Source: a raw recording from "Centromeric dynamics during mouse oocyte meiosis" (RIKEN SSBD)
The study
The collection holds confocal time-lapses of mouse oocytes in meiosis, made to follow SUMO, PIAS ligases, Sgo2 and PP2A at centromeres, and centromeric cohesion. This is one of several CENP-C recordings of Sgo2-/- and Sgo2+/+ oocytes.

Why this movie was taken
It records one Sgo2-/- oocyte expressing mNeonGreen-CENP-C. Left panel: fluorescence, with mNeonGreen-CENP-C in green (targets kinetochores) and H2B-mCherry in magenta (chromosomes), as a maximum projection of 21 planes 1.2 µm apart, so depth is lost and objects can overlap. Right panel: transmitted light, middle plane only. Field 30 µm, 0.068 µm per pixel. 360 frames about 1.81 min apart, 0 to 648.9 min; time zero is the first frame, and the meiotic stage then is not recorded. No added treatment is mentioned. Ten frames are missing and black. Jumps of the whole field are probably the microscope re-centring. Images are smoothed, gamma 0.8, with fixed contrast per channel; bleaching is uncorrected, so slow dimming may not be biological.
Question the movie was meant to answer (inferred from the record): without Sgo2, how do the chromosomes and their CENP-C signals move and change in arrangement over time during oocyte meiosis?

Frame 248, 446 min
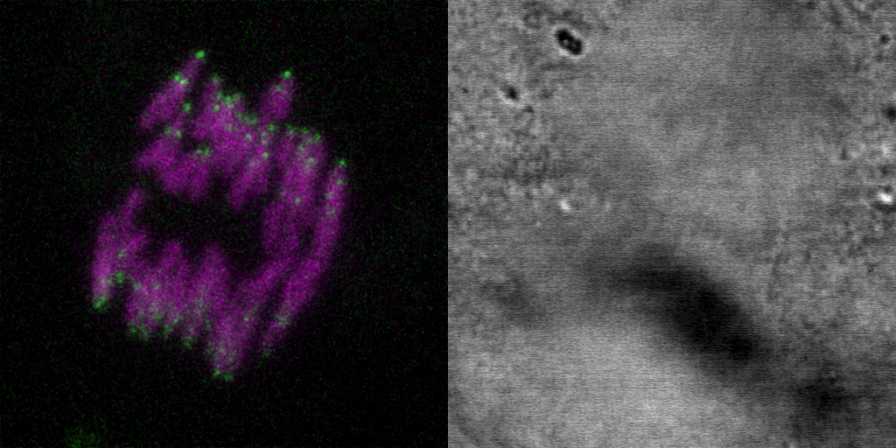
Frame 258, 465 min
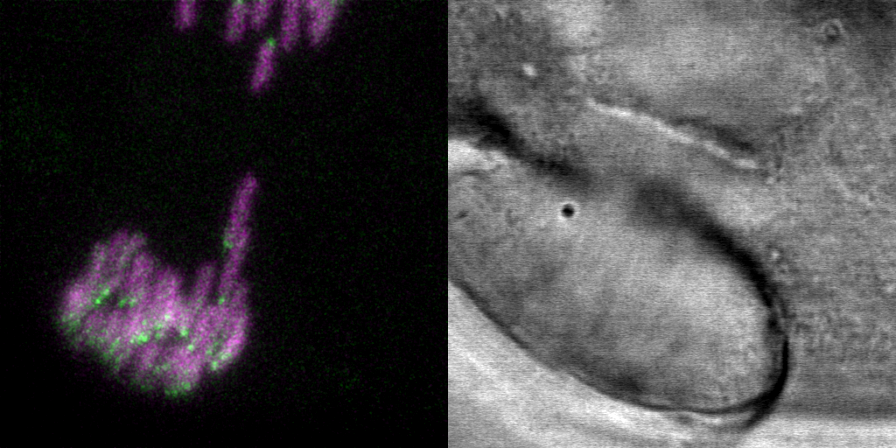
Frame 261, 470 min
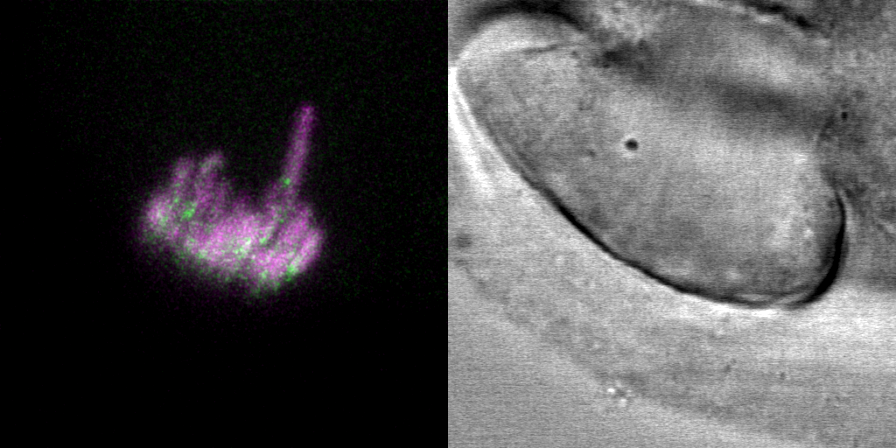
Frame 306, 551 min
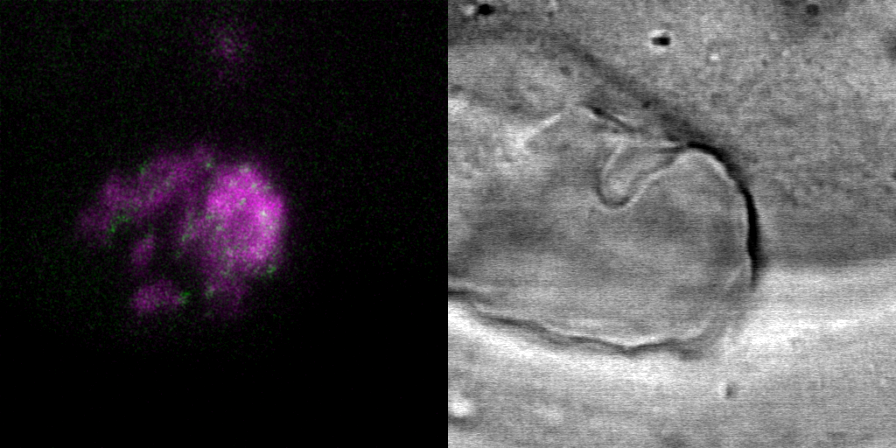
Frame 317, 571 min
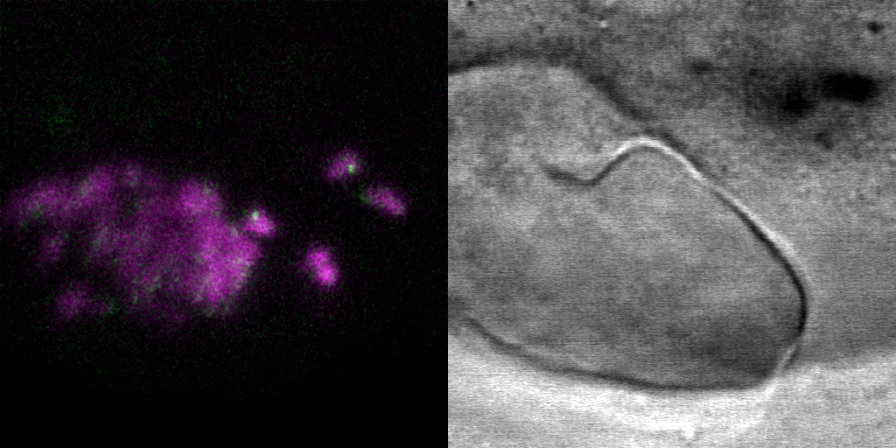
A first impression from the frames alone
CENP-C-channel signal spreads along chromatin after anaphase I, beyond the kinetochore foci. Seen: from about 463 to 499 min the H2B bodies carry a diffuse haze in the CENP-C channel along their arms. In metaphase I (for example 333-351 min) and in the retained chromosomes from 586 min, the signal is confined to foci on clean H2B. The notes treat CENP-C only as foci. Known: CENP-C can bind nucleosomes and DNA, and CDK1 activity falls at anaphase I and rises again for meiosis II. Inference: low CDK1 may let excess CENP-C bind arm chromatin briefly, with release in the egg when CDK1 returns. Crowded foci, depth blur, autofluorescence, or a changed H2B-to-green ratio as chromatids thin could mimic this. I cannot tell from the displayed images whether absolute green intensity rises.

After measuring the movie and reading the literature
CENP-C signal coats chromosome arms after anaphase
In both mouse eggs whose first division was filmed (2 of 2), a tagged centromere protein that just before had marked mainly centromeres also appeared along the chromosome arms within minutes of chromosome separation, more towards the spindle poles than in the middle; in the one egg followed further it had mostly faded relative to DNA by the next division.

What is missing comes first: no free-tag control, CENP-C mutant or kinase test exists in this dataset, and the source paper was not found. The cause is therefore untested.

CENP-C is a kinetochore foundation protein. Shortly before anaphase I it appears as foci on nearly clean chromosomes. In 2 of 2 oocytes that reach anaphase, green signal then spreads along the arms. In the Sgo2-/- oocyte, arm green away from foci goes from 11.9±1.2 to 50.7±10.8 while H2B drops slightly; green/H2B goes from 0.12 to 0.54. In the Sgo2+/+ oocyte the ratio goes from 0.10 to 0.33, partly because H2B falls. Three Sgo2-/- oocytes still at metaphase when their movies end show no late rise (0.06-0.09). The event thus follows anaphase rather than elapsed time, and one wild-type oocyte suggests that Sgo2 loss is not needed.

Could processing produce it? Crowding, max projection and optical recovery can enlarge it, particularly late. They do not readily explain arm-length rods, an isolated edge arm at 0.57-0.71 far from its kinetochore, or arm-to-brightest-signal rising from 0.08 in a bright metaphase frame to 0.23. Raw planes were not available.

In the mutant both daughter sets gain signal, the retained one somewhat less. The polar-body set loses it over about 90 min. The egg set was out of view during the loss; at meiosis II its ratio is 0.15, though absolute arm green is still 21.

Signal is graded: about 0.45 poleward and 0.07 at the centre in the mutant, 0.30 and 0.08 in wild type. Dim pixels and distance from foci exaggerate this. One wild-type laggard stays at 0.05-0.11 while its neighbours reach 0.32-0.38, but both mutant laggards gain signal within minutes. So midzone exclusion holds for 1 of 3.

Other results cut against a simple story. Early meiosis I ratios reached 0.28-0.32 in two movies, and wild-type 10th-percentile green did not rise in absolute terms.

The first reader's idea, falling CDK1, is plausible. The nearest opened paper, PMC6706241, shows a midzone Cdk1 gradient acting on lagging chromosomes in mitotic cells. What is left as new is a transient, spatially graded arm signal of a CENP-C fusion in oocyte anaphase I, which I did not find in ten searches. It merits a free-mNeonGreen control and acute kinase inhibition.

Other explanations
1) Crowded foci, depth blur or max projection as the whole cause: about 5%. Isolated arms away from foci carry it (main 254 edge arm 0.57-0.71 at 4-6 µm from its kinetochore). The mask removes a fixed share of pixels, so crowding probably inflates values after about frame 258. 2) Depth- or colour-dependent attenuation: about 4% as the whole cause. Frame 193 was already bright (99th percentile 168) with arm/99th-percentile 0.08, against 0.23 at frame 256; the later percentile includes haze, which makes this conservative. It can explain part of the absolute rise. 3) H2B bleed-through, gain or autofluorescence: under 3%; H2B per pixel and background fall. 4) Falling H2B denominator: rejected for the main movie; contributes in wild type. 5) Free tag or general stickiness of anaphase chromatin: about 15-20%, not testable. 6) Other recruitment (compaction, cohesin or condensin loss, mitotic-exit CENP-A loading machinery, forming membrane): about 20%. 7) Gradient caused by distance from kinetochores, clipping of dim pixels or focus halos: a real contributor. Midzone values (0.03-0.08) fall below the metaphase value (0.12), as such bias would give. Distance-matched arms of similar H2B differ in wild type (about 0.08-0.12 against 0.20-0.23, frames 236-238), but from one laggard.

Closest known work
Nearest, PMC6706241 (opened): a midzone Cyclin B1-Cdk1 gradient in anaphase phosphorylates an H2B-linked reporter more on lagging than on segregated chromosomes (gradient sensor work in Drosophila cells; other parts also human cells). Same: spatial logic. Left as new: transient arm signal of a CENP-C fusion in oocyte anaphase I, graded along the spindle. PMC8595645 (opened): midzone Aurora B gradient acts on Dsn1 at anaphase kinetochores in human cells; CENP-C used as a kinetochore stain, no arm signal mentioned in passages read. PMC10721191 (opened): Drosophila oocytes, CENP-C on bulk chromatin when CID is overexpressed; metaphase, CID-driven. PMC5245964 (opened): falling CDK activity at anaphase licenses the CENP-A loading machinery at centromeres, not arms. PMC3480639 (abstract only): Repo-Man relocates to bulk chromatin at anaphase on dephosphorylation; same kind, other protein. PMC4236741 (abstract only): CENP-C mislocalised when CENP-A is overexpressed. PMC6891089, a guessed id, was not in the collection.

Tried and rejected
First mask script used gamma-encoded values and a fixed focus threshold; replaced. Full run gave no output; redone on sampled frames. Rejected: Sgo2 dependence (wild type shows the rise, n = 1), polar body only, depth or denominator as the sole cause in the main movie. Unusable profiles: main 261 (line missed the chromosome) and main 250 bridging arm (ran over other foci). The slow fall of arm ratio in early meiosis I, in all five long movies, may be bleaching, rising H2B or rising CDK1, and is not used as support. In my first version I wrote that foci were equally bright in frames 193 and 256 (the second value includes haze), that the retained set was not weaker, and that laggards in general stay unlabelled; all three are withdrawn.

